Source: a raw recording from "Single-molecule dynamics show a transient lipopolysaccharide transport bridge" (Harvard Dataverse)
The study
The authors use single-molecule TIRF microscopy of bacteria (inferred to be live Escherichia coli) with one dye-labelled subunit of the lipopolysaccharide (LPS) transport machine, LptA, B, C, D or E. By general knowledge, these proteins carry LPS from the inner to the outer membrane. Faster recordings serve tracking; slower ones, like this, serve spot lifetimes.

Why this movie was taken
It is one of many lifetime recordings, made to measure how long spots of a labelled subunit last. Grey is LptA, the periplasmic subunit (tag and exact dye unknown). Cells are untreated, with no stimulus recorded. It shows 150 consecutive frames, 0.50 s apart, 0 to 74.8 s, the start of a 200 s recording; exposure is unknown. The single panel is a spot-rich 30.7 µm crop of an 82 µm field, 0.080 µm per pixel after 2x enlargement. Only the cell side next to the coverslip is lit, and cell outlines are not shown. Images are lightly smoothed, with a static background subtracted and fixed contrast; the brightest objects saturate. There is no bleach or drift correction. Spots can also vanish by bleaching, blinking or leaving the lit zone; some may be dye stuck to the glass. Brightness and spot counts are not comparable between movies.

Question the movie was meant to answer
How long do individual labelled LptA spots remain visible in untreated cells, and does this vary between spots?

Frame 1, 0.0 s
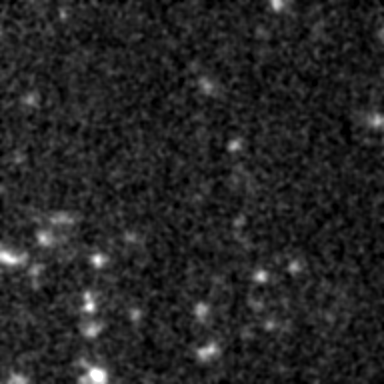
LptA is the periplasmic link in the machine that supplies the E. coli outer membrane with LPS. From other work, LptB2FG uses ATP to extract LPS from the inner membrane and passes it to LptC. LptA's β-jellyroll domains then join LptC to LptD/E in the outer membrane, forming a greasy groove through which LPS is pushed across the aqueous periplasm. LptA is soluble, so a free molecule should diffuse too fast to form a sharp spot, whereas one docked in a bridge is held nearly still. Spot lifetime may therefore report how long LptA stays bound, cut short by bleaching, blinking or leaving the lit zone.

At the start, labelled LptA is sparse, with roughly twenty spots. Several are compact, as expected for single or few confined molecules. Others are hazier, and a dim band about 2 µm long looks like LptA spread along one cell, either several molecules or some moving during the exposure. The saturated streak and brightest spot probably hold several labels, or are dye aggregates. Paired spots lying close together may share a cell, though outlines are not shown. One frame cannot separate bridged LptA from glass-bound dye; persistence and motion must help do that.

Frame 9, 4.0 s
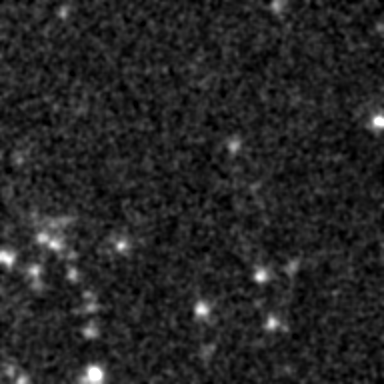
LptA spots already differ in lifetime within four seconds. The two compact spots in the lower half brighten or hold steady, and an isolated spot higher up stays in place though dimmer at the end. These molecules are held nearly still, as expected for LptA docked in a bridge, although dye on the glass would look the same.

Other spots end sooner. One small spot is gone by 1.5 s. A bright one lasts until 2.0 s, then by 2.5 s only a faint smear remains, so a single label probably unbound or bleached. About 2 µm away, a hazy signal that had been wavering tightens into a compact spot by 4.0 s. This could be mobile LptA becoming confined, perhaps even the molecule just lost, but half-second sampling cannot link them.

Spots also appear: a neighbour joins the pair-forming spot beside the dim band by 0.5 s and persists. New arrivals suggest LptA docking from the periplasm, or dyes recovering from a dark state.

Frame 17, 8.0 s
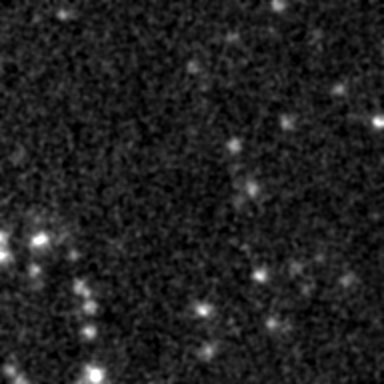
LptA keeps turning over between held and mobile states, while some molecules stay put. The two compact spots in the lower half and the isolated one above have now lasted 8 s, the last fluctuating rather than fading steadily. Others end: the neighbour in the pair beside the dim band is lost between 4.5 and 5.5 s, after about 5 s, and the compact spot farther along broadens into two maxima at 5.5–6.0 s, tightens, then is gone at 8.0 s. That broadening suggests a second label or brief movement before loss.

One site hints at release and recapture. A spot elongates at 4.5 s, leaves a faint smear at 5.5 s, and a brighter compact spot sits about 1 µm away at 6.0 s. This may be one LptA leaving a bridge and docking in another, but two molecules would fit too.

A spot that sharpens at 4.5 s below the isolated one persists, and several dim ones appear in previously empty areas, so bleaching has not outpaced docking or dye recovery.

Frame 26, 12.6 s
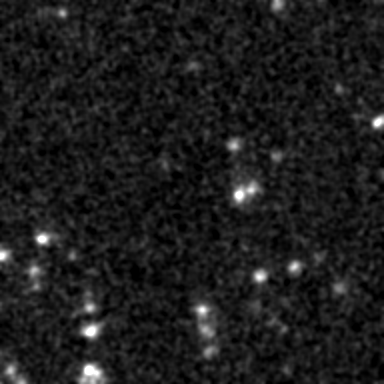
LptA lifetimes now spread from about 1 s to more than 12.6 s, which suggests long-held and short-lived states coexist. The isolated spot and the two compact lower-half spots have lasted since the start, one of the latter briefly elongating at 9.0–9.5 s. In contrast, one spot near the top sharpens at 9.0 s and is gone by 12.0 s, and another lasts only from 10.5 to 11.5 s.

New LptA probably docks beside the spot that appeared below the isolated one: a neighbour about 1.3 µm away emerges at 10.0 s and strengthens through 12.6 s. Gradual strengthening could also mean repeated arrivals, or movement into the lit zone. Below one long-lived spot, new LptA signal at 10.0 s fills the gap down to a dimmer focus already there, making a column about 3.5 µm long, probably molecules moving within one cell.

The brightest spot collapses to haze by 9.0 s, then a compact focus returns nearby at 12.6 s. Recapture of mobile LptA or dye blinking would both fit; simple bleaching alone would not.

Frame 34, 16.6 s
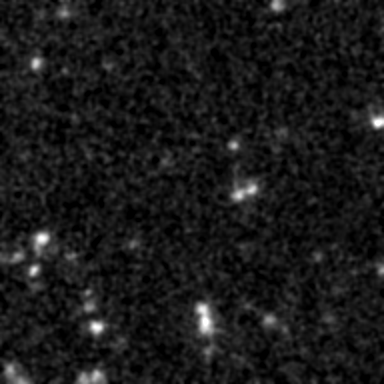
LptA keeps some long stays but ends others abruptly. Two compact spots about 3 µm apart, beside the column, hold position through 15.1 s. One is then gone by 16.1 s and the other, flanked by a faint smear, by 16.6 s. Sudden loss fits unbinding or bleaching of a single label, and the smear weakly favours release. The isolated spot has lasted 16.6 s, and the pair below it persists, its older member dimmer.

LptA near the top of the brightest bottom cluster is lost by 13.1 s, leaving haze, and is nearly absent at 14.6–15.1 s. A compact focus then appears about 0.6 µm away at 16.1 s. That shift argues against blinking of a fixed dye, and suggests LptA docking at a new site, though not necessarily the same molecule.

Short stays continue: a bright partner about 1.5 µm from one steady spot is present at 15.1 s and gone by 16.1 s. Signal in the column gathers into two touching maxima, probably LptA held more tightly there.

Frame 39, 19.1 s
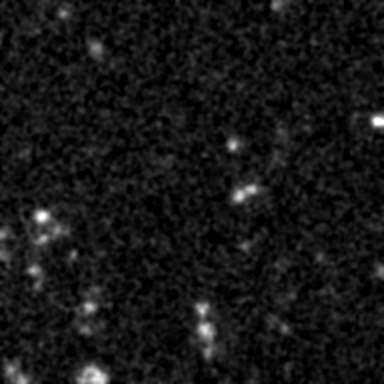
LptA keeps shifting between held and mobile states, and two nearby sites show stays ending differently. One bright focus holds position through 18.1 s, then is gone by 18.6 s, leaving haze and a weaker focus at 19.1 s. Such abrupt loss fits one label unbinding or bleaching, and the haze could be released LptA or another molecule still moving in that cell. A neighbour about 1.8 µm away brightens from 18.1 s, before the loss and where a dim label already sat, so it cannot simply be the same molecule recaptured.

About 8 µm away, a bright focus weakens and broadens by 18.1 s, then a compact one appears about 1.8 µm from it at 18.6 s and is still there at 19.1 s. Dimmer signal stays at the old site while the new focus shines, so these are probably separate labels, although one of several labels could have moved across.

LptA in the column now resolves into three foci, probably several held sites. Elsewhere, an elongated signal peaks only at 17.1 s, whereas the isolated spot has now lasted 19 s and the pair below it persists.

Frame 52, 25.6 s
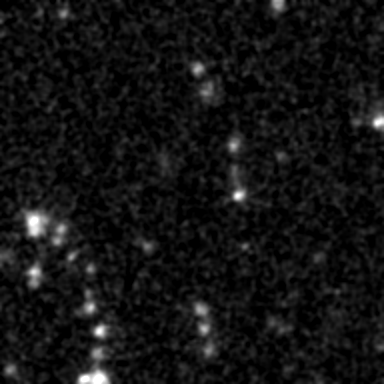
LptA is lost and held again at closely spaced sites. In the left-hand group the focus that appeared at 18.6 s is nearly gone by 19.6–20.1 s, but the older site about 1.8 µm away stays occupied to 21.1 s, so at least two labels were there rather than one alternating molecule. Both give way to haze by 21.6–22.1 s, and at 23.1 s LptA forms a compact focus about 0.8 µm from the first. Redocking of mobile LptA or arrival of another label would fit; the brighter, broader signal at 25.6 s probably includes more than one. In the lower-left cluster, a bright focus shines at 19.6 s close to where one was lost by 13.1 s, then is gone by 20.6 s.

Near the top, faint haze at 20.1–22.1 s precedes foci about 1.9 µm apart by 24.6 s, suggesting mobile LptA becoming confined. New foci also tighten between the bottom cluster and a steady spot by 25.6 s.

The pair below the isolated spot splits its fates: the older member is lost between 23.6 and 24.6 s, after about 19 s, while the newer one, there since 10.0 s, persists with the isolated spot. A third focus beside them lasts only about 2 s.

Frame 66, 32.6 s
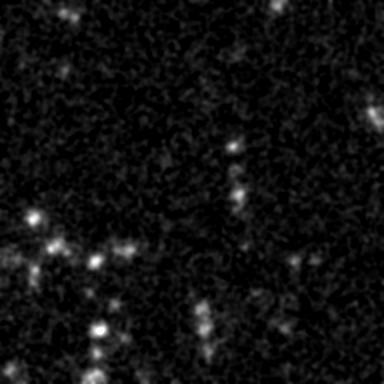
LptA is still finding new holding sites half a minute in, although the diffuse field-wide signal has faded to about a third, so bleaching has not yet exhausted the visible labels. Below the two-peaked bright signal, a compact focus appears between 26.6 and 28.1 s and holds through 32.6 s, as expected for docking in a bridge. A companion about 1.3 µm away is seen only from 28.1 to 29.1 s. Separate signal grows farther out from about 31 s, too late to be a direct handover, so probably another molecule. The bright signal itself stretches into an arc at 29.6–30.1 s and becomes one focus by 32.1–32.6 s, probably because several labels redistribute or are lost separately.

Short stays persist: one upper-left spot lasts from 27.6 to 30.6 s, about 3.5 s. Of the two foci confined near the top at 24.6 s, one is lost by 26.6 s; the other flares and elongates at 31.6 s, perhaps from a second label, then vanishes by 32.6 s. The isolated spot and the surviving pair member below it endure, so long and brief stays still coexist.

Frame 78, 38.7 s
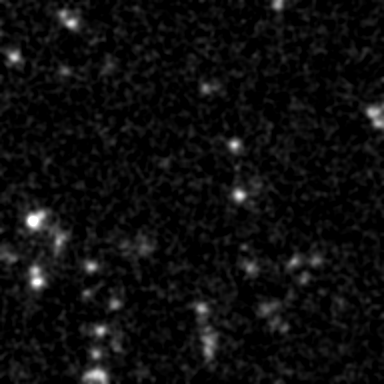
LptA keeps gaining and losing held positions, and some sites now show signal going and returning. Near the top, one member of a close pair is bright at 33.6 s, nearly gone from 34.6 to 37.7 s, then bright again at 38.7 s within about 0.3 µm. Permanent bleaching cannot explain the return; dye blinking or new LptA docking at a reused site could.

A bright focus in the crowded lower group holds from 32.6 to 37.7 s, but by 38.7 s only a dimmer one remains about 0.6 µm away, perhaps LptA rebinding or a weaker label already there. The focus beside it disperses sooner, becoming haze by 35.6 s. The brightest left-hand focus gains an extension from 33.6 s that lasts to the end, probably a second LptA docking close by.

New LptA confined near the upper left persists from 36.6 s, whereas a focus near the central pair appears at 34.6 s and is gone by 36.6 s. The two central foci, about 4 µm apart, are the isolated spot held since 0.0 s and the pair member held since 10.0 s; both persist, so long and brief stays continue.

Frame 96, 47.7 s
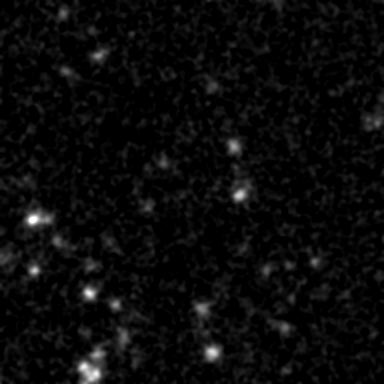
LptA in the column shifts from spread to held. Below its steady upper focus, signal alternates between haze and brief foci about 1 µm apart from 40.7 to 43.7 s, dims at 44.7 s, and from 45.2 s is one compact focus that strengthens and persists. This fits mobile LptA becoming docked, or several labels reduced by loss and capture. The general dimming at 39.7–40.2 s blurs even steady foci, so it is probably defocus, not release.

Other long and brief stays coexist. Both central foci persist, whereas the top-edge focus, present since 0.0 s, is lost between 43.2 and 44.7 s, the right-edge pair decays to haze by 46.2 s, and the upper-left LptA confined at 36.6 s is gone by 43.2 s. Two foci in the crowded lower-left group, at 42.7–43.2 s and 44.2–44.7 s, each last only about 1 s, yet another brightens from 46.7 s where a dim label sat, probably by new docking or dye recovery.

The brightest left-hand focus stays fixed while its extension moves from one flank to below, then to the side, so that companion was probably mobile or replaced rather than one stably docked LptA.

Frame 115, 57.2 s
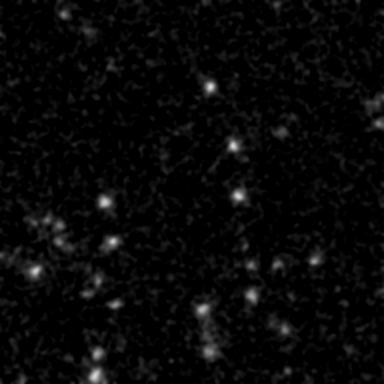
LptA loses one of its longest-held left-hand sites while newer ones form. The brightest left-hand focus dips at 54.2 s, is back at 54.7 s, and then leaves only dim, scattered signal from 55.2 s. A member of the bottom cluster fades between 52.7 and 54.2 s and is gone from 55.2 s. Unbinding and bleaching would both fit these losses.

Between the two persistent central foci, LptA is held only briefly and repeatedly: short-lived foci at 50.2, 51.7 and 54.7 s lie within about 1 µm of a very bright one at 55.7–56.2 s that is gone by 56.7 s. The first and last share nearly the same place, so mobile LptA may return to one site, or a dye there may blink. By contrast, a focus to the right of the column appears by 50.2 s and holds to the end, while LptA near the top sharpens from haze at 56.7–57.2 s.

The column's lower focus holds for about 5 s and then falls to about half its brightness between 49.7 and 50.7 s, staying in place apart from spreading into a band at 55.7 s. One of two labels leaving or bleaching would fit. Its upper partner tightens at 51.7–52.2 s, so neighbouring molecules change state separately or LptA redistributes between sites.

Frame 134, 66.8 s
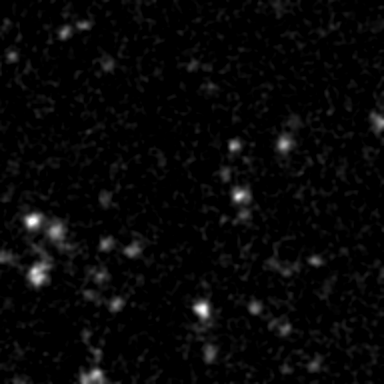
LptA in the left-hand group passes from mobile to held. Its signal is dim and scattered at 57.2 s and a shifting patch at 62.2–63.8 s, then two touching foci at 65.3 s. By 66.8 s two foci lie about 2 µm apart, one compact and very bright. LptA probably docked at different sites in turn, although new or recovering labels could contribute.

Nearby, one focus is lost between 58.7 and 60.2 s. Below it, LptA disperses by 58.7 s, is sharp at 62.2 s, is lost again by 63.8 s and leaves two weak foci at 66.8 s. Recapture or blinking fits this recurrence; permanent bleaching of one label does not.

The focus right of the column is last seen at 57.7 s, about 8 s after appearing, whereas a dim upper-left focus visible since 0.0 s vanishes only at 65.3–65.8 s. Both central foci persist, the upper dimming at 65.3–66.3 s and recovering in place. A neighbour of the lower one shines at 64.3–65.8 s, within about 0.2 µm of foci seen at 50.2 and 55.7 s, so this site is reused or its dye blinks. In the column, the upper focus strengthens as the lower weakens, possibly through redistribution.

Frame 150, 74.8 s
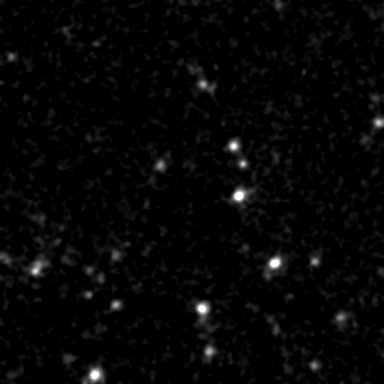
LptA in the left-hand group goes back from held to mobile at its upper sites. The very bright focus dims while its neighbour brightens at 67.3–67.8 s, both form a curved train at 68.3 s and are lost by 68.8 s, leaving haze; one compact focus returns only at 71.8 s. Probably several labels were released along a cell, with bleaching adding to the loss. A lower site in the group stays occupied, so not all LptA there let go.

A few micrometres away, LptA flares at 69.3 s where a dim label sat, holds through 71.8 s, lies about 1.1 µm off at 72.3 s, then is gone by 73.3 s. Brief docking followed by recapture would fit, as would two labels.

Upper-right LptA travels: a focus shifts about 2.3 µm in 2.5 s, from 66.8 to 69.3 s, before vanishing. It is probably one molecule sliding along a cell, so a visible focus need not be docked in a bridge. By contrast, LptA right of the column forms a compact focus by 68.3 s that lasts at least 6.5 s, and the two central foci survive after 75 and 65 s.

Even steady foci blur at 72.8–73.3 s and sharpen at 74.8 s; this is probably defocus, so that late tightening is not evidence of docking.

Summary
From other work, LptA joins the inner-membrane LptB2FGC complex to LptD/E in the outer membrane, so LPS can cross the periplasm (PMC8727689). A sharp, still focus may mark LptA held in such a bridge, and shifting haze probably marks mobile LptA.

LptA mixed long stays, short stays and apparent recapture throughout. Most foci lasted only about 1–3 s. Two right of the column held from 0 to about 16 s, and the older member of the central pair lasted about 19 s, from 4.5 s. Signal in the column became three foci (19.1–25.6 s), one strong lower focus beneath the steady upper one (45.2–49.7 s), briefly a band (55.7 s), then a lower focus again by 74.8 s. The left-hand group sharpened by 66.8 s and its upper foci were lost by 68.8 s.

The isolated spot stayed for all 75 s and the lower central focus for 65 s, from 10.0 s. The column's upper site, the right-edge site and a lower left-hand site were also occupied from start to end, with varying brightness, though not necessarily by one molecule.

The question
Partly answered. Visible lifetimes clearly vary. For foci that both appeared and ended here, the median was about 1–1.5 s and nine in ten ended within about 6.5–9 s, depending on the brightness cut-off. About half of those present at the start ended within 10–13 s; such foci are biased toward long stays, and have only minimum durations.

The movie does not give binding times. The field-wide diffuse signal halved in about 20 s and fell nearly tenfold by the end, so bleaching is probably substantial, yet bright foci fell only from about 25 to 17–19 because new ones kept forming. Blinking, brief defocus (near 40.2 and 72.8–73.3 s), replacement at one site and glass-bound dye also remain possible, and brighter foci may hold several labels. The durations do not establish distinct kinetic classes.

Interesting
1. Reused sites. Between the central foci, LptA shone briefly at 50.2, 55.7 and 64.3–65.8 s within about 0.2 µm. A bridge platform may outlast each LptA, though blinking would also fit. Confidence: moderate for recurrence, low for cause. Test: two-colour imaging with LptD or LptC, plus a blinking control in fixed cells.

2. Very stable sites. The central foci wander by less than about 0.1 µm over 65–75 s, without steady dimming while the diffuse signal fades. They could be exceptionally stable bridges or stuck dye. Confidence: high for stability, low for identity. Test: cell outlines, an unlabelled strain, a bridge-defective LptA, and varied frame intervals to separate bleaching from unbinding.

3. Slow mobile signal. An upper-right focus moved about 3.4 µm from 65.8 to 69.3 s while remaining visible, and haze or bands appear elsewhere. Some LptA may ride LptB2FGC in the inner membrane without reaching LptD; several free, blurred molecules would also fit. Confidence: moderate for motion, low for carrier. Test: fast tracking with labelled LptC, and LptD depletion, which should increase this state if LptA is not degraded; in other work LptD depletion lowers LptA levels (PMC8727689).

